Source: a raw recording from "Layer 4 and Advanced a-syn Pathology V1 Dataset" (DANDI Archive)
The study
Alpha-synuclein preformed fibrils, which seed Lewy-like aggregates, were injected into mouse primary visual cortex (V1), and neuronal calcium was imaged there in living mice: layer 4 at 3-6 months after injection, and another mouse line at 11-13 months.

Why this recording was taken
It is one of many runs collected to follow V1 activity over time; nobody chose it for what it shows. It is a spontaneous run, 5 months after injection, in a live Scnn1a-Cre:GCaMP8s mouse; the file does not say whether it received fibrils or was a control. GCaMP8s, mainly in layer 4 excitatory neurons, brightens when they fire and does not label aggregates. Left: two-photon fluorescence. Right: same field, rise above each pixel's 30th percentile in this clip, 0% (black) to +111% (white); fine speckle is noise, embossed edges are tissue motion. The clip is 59.6 s (150 frames) from raw frames 1688-2287 of 3000 at 10 Hz, four averaged per frame, so faster events are blurred. Frames were rigidly aligned and smoothed; bleaching is uncorrected. Scale and depth are not given; the picture may be rotated or mirrored.

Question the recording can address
Which cells change brightness without a recorded visual stimulus, when, and how are these changes distributed in the field and in time?

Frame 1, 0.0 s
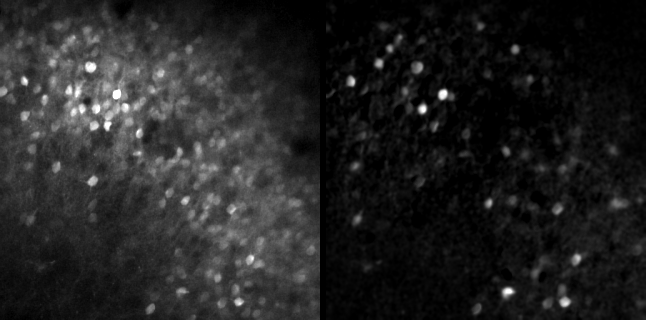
Layer 4 excitatory neurons form the main thalamic input stage of primary visual cortex: they receive visual thalamic drive, excite one another, are held in check by local inhibition, and pass activity chiefly to layer 2/3. With no recorded stimulus, ongoing thalamic and cortical input and shifts in arousal can still make them fire. Spikes admit calcium, which GCaMP8s reports as a brighter soma. The run asks which neurons do this, when, and whether together. In the wider study, seeded alpha-synuclein might disturb such activity, but this mouse's treatment is unknown and aggregates are unlabelled.

The network is now in a sparse, scattered state. Labelled somata crowd a broad diagonal band, probably layer 4 cut obliquely, amid diffuse neuropil signal; the dark gaps are probably vessels. Only a couple of dozen cells stand clearly above their own low baseline, strongest in two near neighbours within the dense cluster and a few near the band's other end, while most cells around them stay quiet. Several cells bright in the fluorescence view show little rise, so their brightness more likely reflects indicator level or resting calcium than current firing. One averaged frame cannot separate new responses from decaying ones, or establish synchrony.

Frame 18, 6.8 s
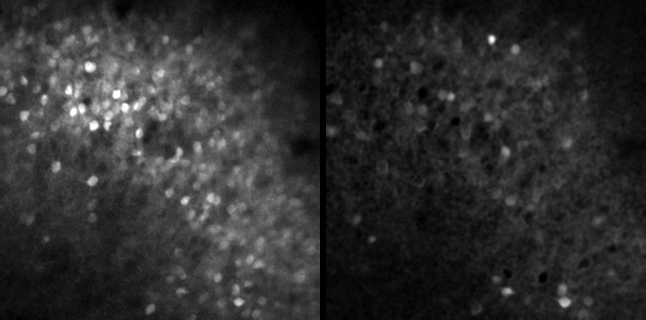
The layer 4 neurons are firing in staggered, individual episodes rather than as one group, while the diffuse signal between them flares briefly several times. The two neighbours that led the first frame fade within about a second, as expected when firing slows and calcium is cleared. An isolated neuron below the band then brightens, with a short process showing, by 1.2 s, and is largely back down by 4.4 s. One cell at the band's upper edge comes on by 2.4 s and is still bright at 6.8 s, longer than a brief GCaMP8s response normally lasts, so it probably keeps firing.

The diffuse signal rises across much of the band at 2.0, 4.8 and, most strongly, 6.8 s, when it is about 15% above its median. At 6.8 s the cells keep their places and shapes, and quiet somata gain about as much light as the gaps between them; many look dark or ring-like because that gain is a smaller fraction of their higher baseline. Calcium in many fine dendrites and axons, perhaps driven by a shared input or arousal change, therefore fits better than a depth shift, but nothing recorded here confirms the drive.

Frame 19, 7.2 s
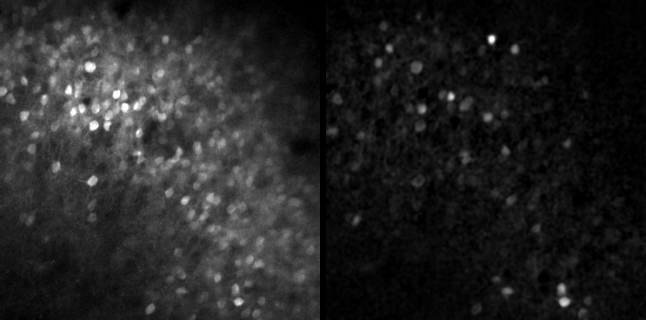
The band-wide rise falls away within about 0.8 s, so the layer 4 population did not settle into a lasting shared active state. About a quarter of the rise is left at 7.2 s. GCaMP8s can follow a fall that quick: its half-decay was about 0.2 s in fly visual neurons (PMC10060165). The somata keep their positions and outlines through the rise and fall, and the added light was no weaker between cells than over them, so a tissue displacement is unlikely. A brief pulse of calcium in many dendrites and axons is the better reading. In layer 2/3 of V1, neuropil signals are coherent over at least 200 µm while single somata follow them only weakly (PMC5519560), which would fit somata staying separate here. A field-wide optical change that mainly adds unfocused light is not excluded.

Somatic firing still looks sparse and cell-specific. The long-lasting cell at the band's upper edge stays bright, as do its neighbour and an adjacent pair near the band's far end, so their calcium is high on both sides of the flash. Several somata in the dense cluster stand out more clearly, partly because the background around them has dropped, so their joint appearance is not good evidence of synchronous firing.

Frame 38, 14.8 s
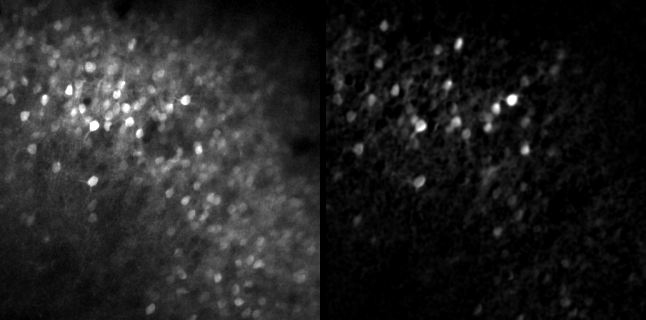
Activity has moved to a different subset of layer 4 neurons, mainly in the dense cluster. The far-end pair fades sharply by 8.4 s. The long-lasting upper-edge cell dips at 8.8-9.2 s, is strong again at 9.6 s and nearly down by 12.4 s, so it probably fires in repeated bouts. One cluster neuron is bright by 9.6 s, and by 11.2 s several others have joined it: a neuron with a visible process, a short row of neighbours and, more weakly, the isolated neuron below the band. Two of the row were already faintly up at 9.6 s, so recruitment looks staggered. Shared input or local recurrent excitation could explain this grouping, but neither is shown.

Many of these cells stay elevated for over 3 s, and some dim at 13.6 s and strengthen at 14.8 s, suggesting repeated firing rather than one slow decay. Embossed texture at 14.8 s means motion may inflate that last rise. The diffuse signal flashes across the whole band at 8.4 s, about 12% above the adjacent frames, without moving the cells or recruiting the quiet far end; any shared neuropil input was therefore brief and did not bring a band-wide active state.

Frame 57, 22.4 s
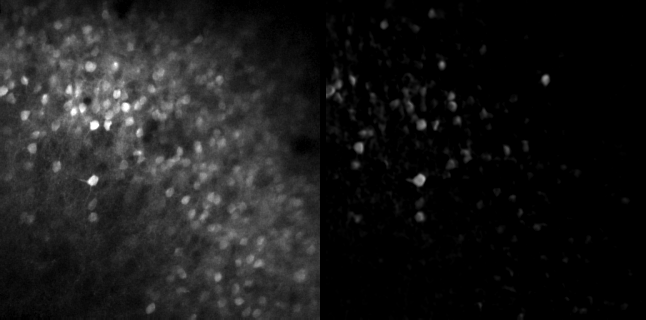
The cluster's layer 4 neurons extend their active episode to about 18.4 s, then most fall quiet. Their elevation outlasts the texture at 14.8 s, so motion does not explain that rise. Members peak in turn: one end of the row leads at 14.8-16.0 s, its other end strengthens by 17.2 s, and two cluster neurons and the isolated neuron are strongest at 18.4 s. Such staggering suggests individual firing under a loosely shared drive, external or recurrent, rather than one synchronous burst.

By 20.0 s most responses have dropped, and the row is nearly down by 21.2 s, as expected when firing slows and calcium clears. Embossed texture at 20.0 s and crescent-shaped cell edges at 22.4 s mean movement or a depth shift probably adds to the drop, and also to the darkening of the far end, although less neuropil activity could contribute. Activity does not stop: one cluster neuron brightens at 21.2 s, the isolated neuron is strong again at 22.4 s, and a separate upper-edge cell newly appears.

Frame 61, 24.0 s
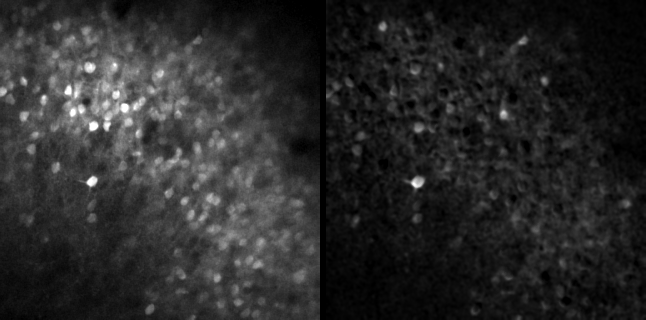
The layer 4 population stays sparse while one neuron keeps firing, until a band-wide change arrives in the last 0.4 s. The isolated neuron below the band holds its strong signal throughout, even across that change, so it is probably still spiking rather than clearing one burst. The upper-edge cell that had just appeared fades gradually from 22.4 s, and the weaker cell below the isolated neuron also dims, consistent with falling firing. Another upper-edge neuron rises from 23.2 s.

At 24.0 s diffuse signal fills much of the band, about 15% above the adjacent frames, while many somata sit in it as dark holes, as at 6.8 s. The tissue shifts sideways by about half a pixel, but quiet somata gain as much light as the gaps between them instead of losing it, so the plane has not obviously moved in depth. Dendrites and axons sharing a brief input fit this best. An elongated cell also appears at the upper edge and a mid-band neuron, faintly rising by 23.6 s, brightens with a process above it; both may be starting to fire.

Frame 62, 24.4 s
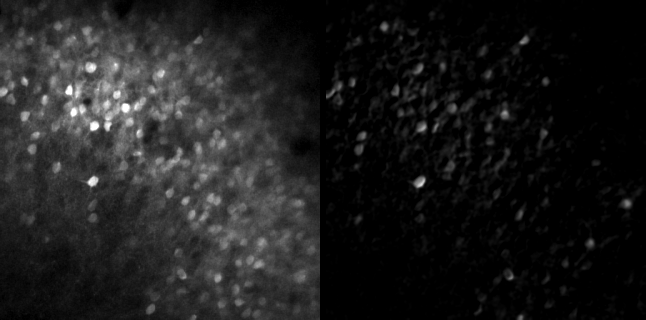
The layer 4 population did not enter a lasting shared active state: the diffuse rise of 24.0 s disappears within 0.4 s, and the neuropil near the far end drops to or below its low baseline. A single brief input to dendrites and axons should leave some calcium signal in the next frame with GCaMP8s, so this complete return is faster than expected and an optical contribution to the flash remains possible. Somata across the field are displaced together by about half a pixel sideways, and many in the dense cluster show one-sided crescents. This sideways movement makes many of the small new rises weak evidence of firing, but it cannot by itself create or remove the diffuse rise.

A few neurons probably do have raised calcium. The isolated neuron stays strong, although its lopsided signal makes its level uncertain. The mid-band neuron persists while the process above it mostly vanishes, as thin processes often clear calcium sooner than the soma. The elongated upper-edge cell also persists. Near the far end, one edge neuron stays bright, and another, faint at 24.0 s, stands out more clearly with fine processes; it may be firing, though displacement could sharpen its outline.

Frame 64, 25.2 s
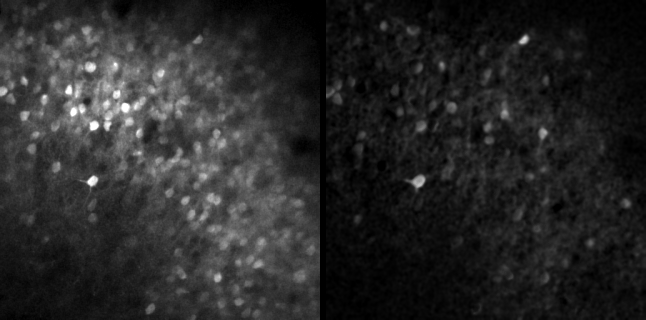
The layer 4 tissue settles back, leaving only a few neurons as credible candidates for ongoing firing. The sideways displacement lasts through 24.8 s. By 25.2 s the crescents in the dense cluster have largely gone, and many of its small rises have weakened, supporting movement as their cause. In the same step the neuropil brightens across the band again, to about 9% above its median. Cells are back in register and somata gain as much as the gaps between them, so this is unlikely to be mere recovery of the imaging plane; a second brief shared input to dendrites and axons is more plausible, with a field-wide optical change the main alternative.

The isolated neuron is strong again in both soma and short processes, so its calcium probably stayed high throughout. The elongated upper-edge cell, present since 24.0 s, strengthens as the texture clears, supporting real firing. A mid-band neuron with a descending process also brightens, while the far-end cells dim, so no common somatic burst is evident. Refocusing could contribute a little to either change.

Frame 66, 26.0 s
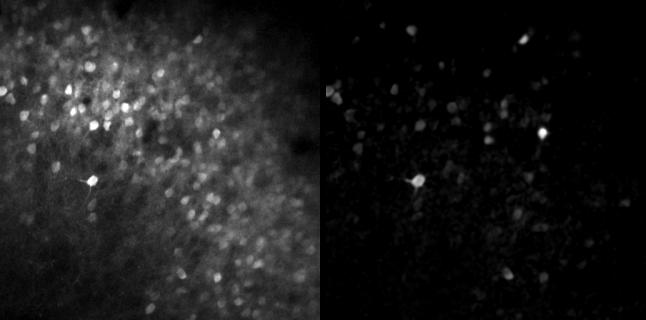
One mid-band neuron now fires strongly while the layer 4 neuropil around it quiets. Its soma jumps by 25.6 s and remains bright at 26.0 s, so its rise at 25.2 s was probably the start of real firing rather than mainly refocusing. Its descending process, probably a dendrite, is clearest at 25.6 s and then fades while the soma stays high. Thin processes usually clear calcium faster than somata, though a slight focus change could do the same.

The diffuse signal drops over two successive frames, to or below its low baseline across the upper and outer band. Many somata stay recognisable and some remain raised, so less shared input to dendrites and axons is plausible, but residual depth movement is not excluded.

The isolated neuron and the elongated upper-edge cell stay active, the latter slightly weaker by 26.0 s, while a far-end neuron strengthens. Firing is therefore still cell-specific, with no common burst.

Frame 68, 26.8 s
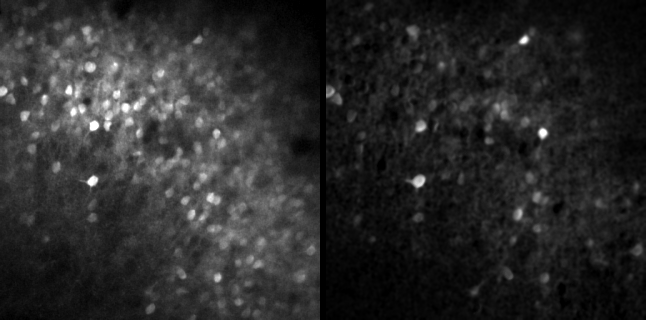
A neuron in the lower part of the dense cluster starts a new episode of firing, while the layer 4 neuropil recovers from its low. This soma, only faint at 26.0 s, is clearly bright by 26.4 s with a descending process, probably a dendrite. By 26.8 s the process has faded but the soma has not, the same order as in the mid-band neuron, so real firing is likely.

The diffuse signal returns across the band within 0.4 s and climbs further at 26.8 s, to about 10% above its median, while the cells stay in register. GCaMP8s can report renewed input to dendrites and axons that fast. The dark gaps at 26.8 s mostly mark somata whose higher baseline makes a similar added signal look smaller; they are weak evidence of movement. The small group brightening toward the far end, and a newly visible cell with a process there, are still faint against this raised background and remain tentative recruits.

The isolated, mid-band and elongated upper-edge neurons stay active, while the far-end neuron that had strengthened dims: turnover, not a common burst.

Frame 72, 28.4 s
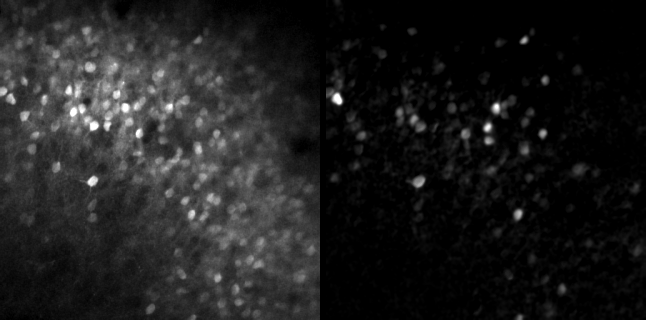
Layer 4 firing passes to a new subset of neurons while the earlier leaders wind down. Beside the dark gap in the dense cluster, probably a vessel, the lower of two stacked neurons strengthens first, by 27.6 s, and its partner catches up and overtakes it by 28.0-28.4 s. A neuron just above them climbs over the same period, as does one at the cluster-side end of the band. Their staggered onsets fit a loosely shared drive, local or external, better than one volley.

The mid-band and isolated neurons decline but stay raised, and the lower-cluster neuron has largely dimmed by 27.6 s, so its episode was short. Among the tentative far-end group, one neuron strengthens to 27.2-27.6 s, supporting real firing, while most of the others fade.

Tissue movement probably causes the diffuse, embossed rise at 28.0 s, gone by 28.4 s. The new responses began before it and outlast it. Neuropil then falls low, which residual depth shift or reduced input could explain.

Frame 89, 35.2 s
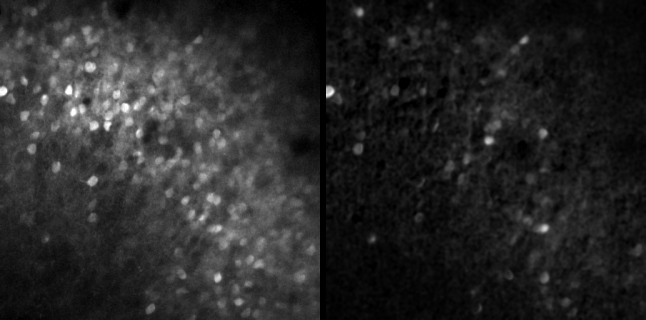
Layer 4 firing shifts from the dense cluster to two separate places: the band's far end and a neuron cut by the field's edge beyond the cluster's outer end. The edge-cut neuron brightens by 31.6 s, is strong at 32.8-34.0 s and reaches the strongest response in the field by 35.2 s, so it probably keeps firing. The isolated neuron stays strong to 31.2 s, then is nearly at baseline by 32.4 s, as expected if it stopped spiking and cleared its calcium. The mid-band neuron has almost gone by 30.8 s. In the stacked pair the upper neuron fades while the lower stays bright to 35.2 s, so even close neighbours end their episodes separately.

Two far-end neurons jump together at 31.6 s, with weaker cells beside one of them. One stays strong to 34.0 s while the other fades, which fits separate firing after a loosely shared onset better than refocusing alone.

The neuropil dips for one frame at 30.8 s, recovers by 31.2 s, then stays near its median until a brief band-wide rise at 35.2 s. Cells remain in register and keep their contrast in that rise, so input to dendrites and axons is more plausible than depth drift.

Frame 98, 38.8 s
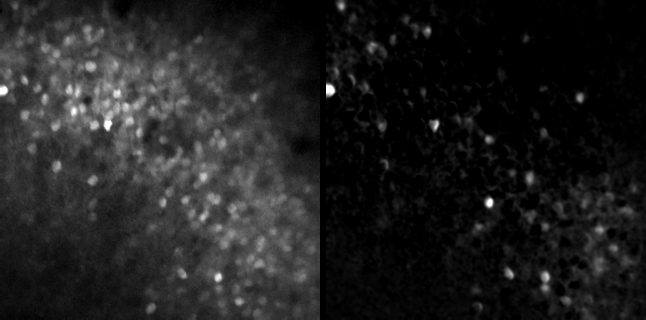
Layer 4 firing stays staggered, strongest in the edge-cut neuron and toward the band's far end, while the imaging plane probably shifts in depth from about 37.2 s. The edge-cut neuron holds its maximal displayed response from 35.6 to 38.4 s, starting before that shift, so sustained firing is likely. One far-end neuron strengthens from 36.4 s, peaks at 37.6 s and then weakens; the other jumps at 37.2 s, just as somata begin to darken, and remains strong. The neuron beyond the vessel gap strengthens by 36.0-36.8 s and fades by 38.4 s, while the lower cell of the stacked pair keeps raised calcium until it weakens at the end.

Other recruits are less certain. An outer-edge neuron appears at 37.2 s, and a lower-edge neuron and a cluster neuron with a short process at 38.8 s, while several previously bright cluster somata dim or disappear from the fluorescence view. They may be firing, newly in focus, or both.

The neuropil falls by 36.0-36.4 s, then returns. At 38.8 s it collapses across the upper band but stays raised at the far end, where the rise has lasted about 2 s. Locally shared input to dendrites and axons could sustain it, but the many dark somata there mean an uneven depth shift could too.

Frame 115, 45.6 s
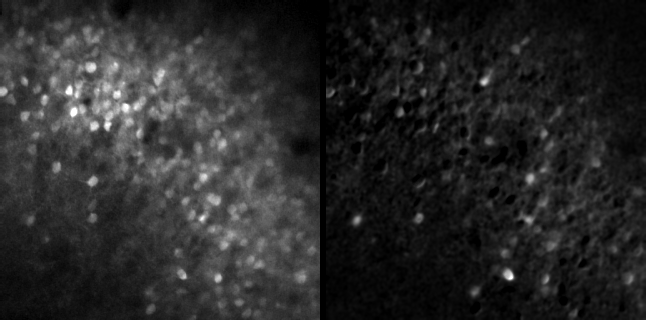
The far-end neuropil rise ends by 40.0 s, while the layer 4 neurons continue in separate episodes. The dark somata around that rise vanish too, favouring tissue displacement, although 1.2 s is also long enough for calcium to clear. The edge-cut neuron declines unevenly from 39.2 s, so its long episode is ending. The lower-edge and outer-edge recruits also outlast the displacement and fade over several seconds, so they were probably firing rather than just in focus.

Two cluster neighbours brighten at 41.2 s: one is nearly down by 42.4 s, the other lasts longer. By 43.2 s a neuron beyond the vessel gap peaks after a faint start, and two neurons below the band become prominent and stay raised to 45.6 s. These staggered changes again argue against one volley. Diffuse signal flashes across the band at 41.6 and 43.2 s, each for one frame, with cells in place, so brief input to dendrites and axons is plausible.

At the far end, one of the two leading neurons gradually dims while the other jumps at 45.6 s, probably with renewed firing. Embossed texture and dark holes across the band in that frame point to movement, so the jump's size and the diffuse rise are uncertain.

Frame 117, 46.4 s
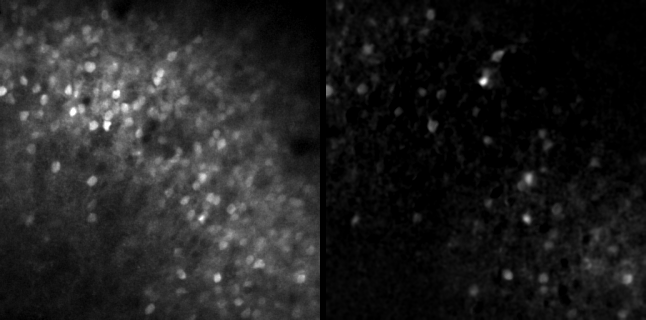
A neuron at the upper edge of layer 4 is now the clearest active cell. Its soma, already raised at 45.6 s, strengthens by 46.0 s and stays strong as the embossed texture clears, so it is probably firing. A weaker profile beside it could be its process or a neighbour. Just above, an elongated cell stands out only at 46.4 s, when the imaging plane also seems to change, so refocusing may explain it.

Two mid-band neurons also keep raised calcium across the disturbance, while the two below the band fade, consistent with their episodes ending. The far-end neuron drops sharply by 46.0 s, so its jump at 45.6 s was either a brief burst or partly movement.

The diffuse signal falls to or below its low baseline across the upper band by 46.4 s but stays faintly raised at the far end. Recovery from displacement is the likelier main cause, though less input to dendrites and axons could contribute.

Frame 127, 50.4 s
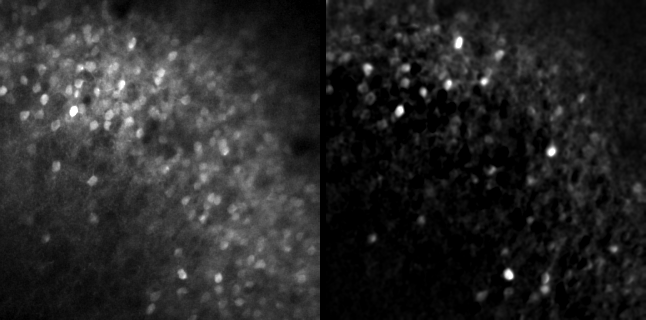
The layer 4 tissue moves through a different imaging plane from about 46.8 s, and as it partly returns a scattered set of neurons is firing along the band. At 47.6 s familiar cluster somata blur or vanish and others appear, a larger mismatch than anywhere earlier in the clip, and no sideways shift restores the match. This depth displacement eases by 48.8 s. The upper-edge cell's dimming from 46.8 to 48.4 s falls within it, so its return by 49.2 s, with a sideways process that is probably a dendrite, may be new firing, regained focus or both. A cluster neuron that appears at 47.6 s is ambiguous for the same reason, although a lower neighbour climbs afterwards. A neuron near the process's far end is strong by 50.4 s; this does not show a connection.

Widely separated neurons at the topmost edge, beyond the vessel gap and at the lower far end are clearly rising by 49.6 s and stronger at 50.4 s, after the worst displacement. Their overlapping but staggered rises suggest a loosely shared drive, or simply chance. They precede the diffuse rise with dark somata at 50.4 s, which probably includes movement.

The elongated upper-edge cell remains raised for 4 s. The inner neuropil's drop at 47.2-48.4 s cannot be separated from the plane change.

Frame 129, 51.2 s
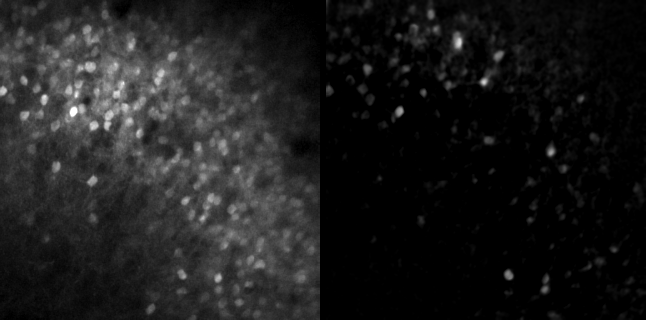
The scattered layer 4 neurons are winding down together, but not equally. The topmost-edge neuron, the one beyond the vessel gap and the one at the lower far end all dim by 51.2 s, as expected if firing slows and calcium clears. Part of that shared drop may be a depth shift: the topmost cell's signal becomes lopsided, and a short process stands out above the one beyond the vessel gap.

The two neurons joined by the sideways process separate clearly. The upper-edge cell keeps high calcium, with the process still faintly visible, while the neuron near its far end has mostly faded by 50.8 s, so its episode was brief. The elongated cell changes little, and weak mid-band recruits are too faint to call.

The neuropil falls over two frames to or below baseline across the inner band and much of the far end, and the dark somata vanish with it. This again suggests movement, although 0.8 s also allows some real decline in dendritic and axonal calcium.

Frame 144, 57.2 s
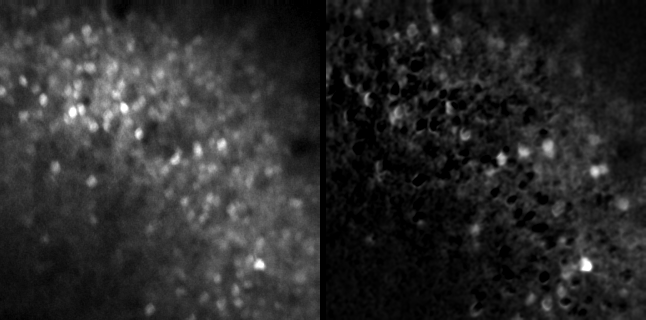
Layer 4 firing shifts to the band's far end and then to a row beyond the vessel gap, again without one common burst. Most earlier leaders are weaker by 52.0 s. At 53.2 s a topmost-edge neuron, an outer far-end neuron and an inner-edge neuron stand out. The inner-edge cell has largely faded by 54.4 s, while the outer one declines gradually and the topmost lasts to about 56.0 s. Another far-end neuron rises from 53.2 s, is strong by 54.4 s, dips, then is brightest at 57.2 s, suggesting repeated firing.

Two dense-cluster neurons brighten by 56.0 s and remain bright in fluorescence at 57.2 s, although their rises look lopsided. The row's three neurons are faint to moderate at 56.0 s and strong at 57.2 s. A loosely shared drive could recruit them, but dark somata and a diffuse rise, seen also at 53.2 s and gone by 54.4 s, suggest depth movement inflates this. The outer-edge pair, clear only at 57.2 s, is therefore tentative.

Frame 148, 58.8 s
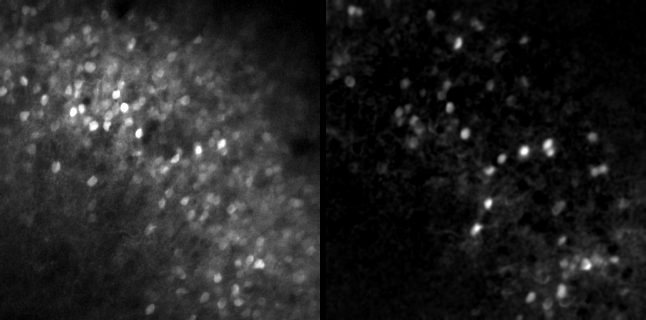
Layer 4 firing stays concentrated in the row beyond the vessel gap, and its persistence shows that movement did not create the responses there. The two outer positions in the row strengthen to 58.0 s and remain bright as the dark somata and diffuse rise fade. The outermost resolves into two touching somata by 58.4 s, so the row has at least four neurons rather than the three I counted. The outer-edge pair I called tentative also persists, peaking near 57.6 s and then dimming slowly, as expected of real firing with calcium clearing.

An upper-edge neuron starts by 57.6 s and stays strong, while the vessel-side cluster neuron peaks near 58.0-58.4 s. The leading far-end neuron drops by 58.0 s as weaker neighbours appear. Such overlapping but unequal episodes fit a loosely shared drive, not one volley.

Two inner-edge neurons jump at 58.8 s, just as somata and fine processes sharpen across the band. They may be firing, newly in focus, or both; the low neuropil signal is similarly ambiguous.

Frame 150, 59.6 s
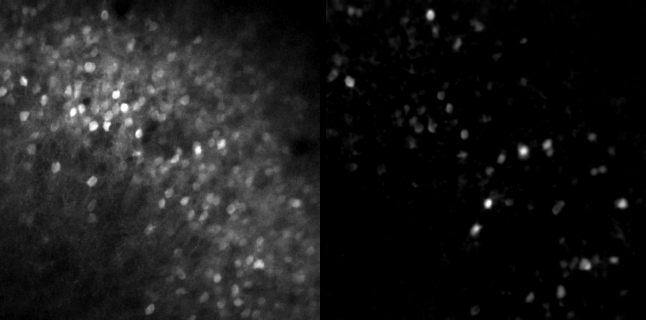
The layer 4 neurons end the clip as they began, in separate episodes: most of the last group winds down while a few others start. In the row beyond the vessel gap, one neuron keeps strong calcium while the touching pair and the inner members dim steadily. The upper-edge, vessel-side and leading far-end neurons also decline, as expected when firing slows and calcium clears.

The two inner-edge neurons outlast the sharpening of 58.8 s, the upper staying strong and the lower weakening slightly, so real firing is now likelier than refocusing alone. An outer-edge neuron jumps by 59.2 s and holds. A topmost-edge neuron and one at the outer end of the cluster climb over two frames, against the general decline.

The neuropil drops to or below baseline across most of the band within 0.4 s and stays there. Most somata keep their shape, so less shared dendritic and axonal activity is plausible, but the speed leaves a depth shift possible. Across this minute, activity turned over cell by cell, with no convincing population-wide burst; that cannot reveal whether fibrils were given.

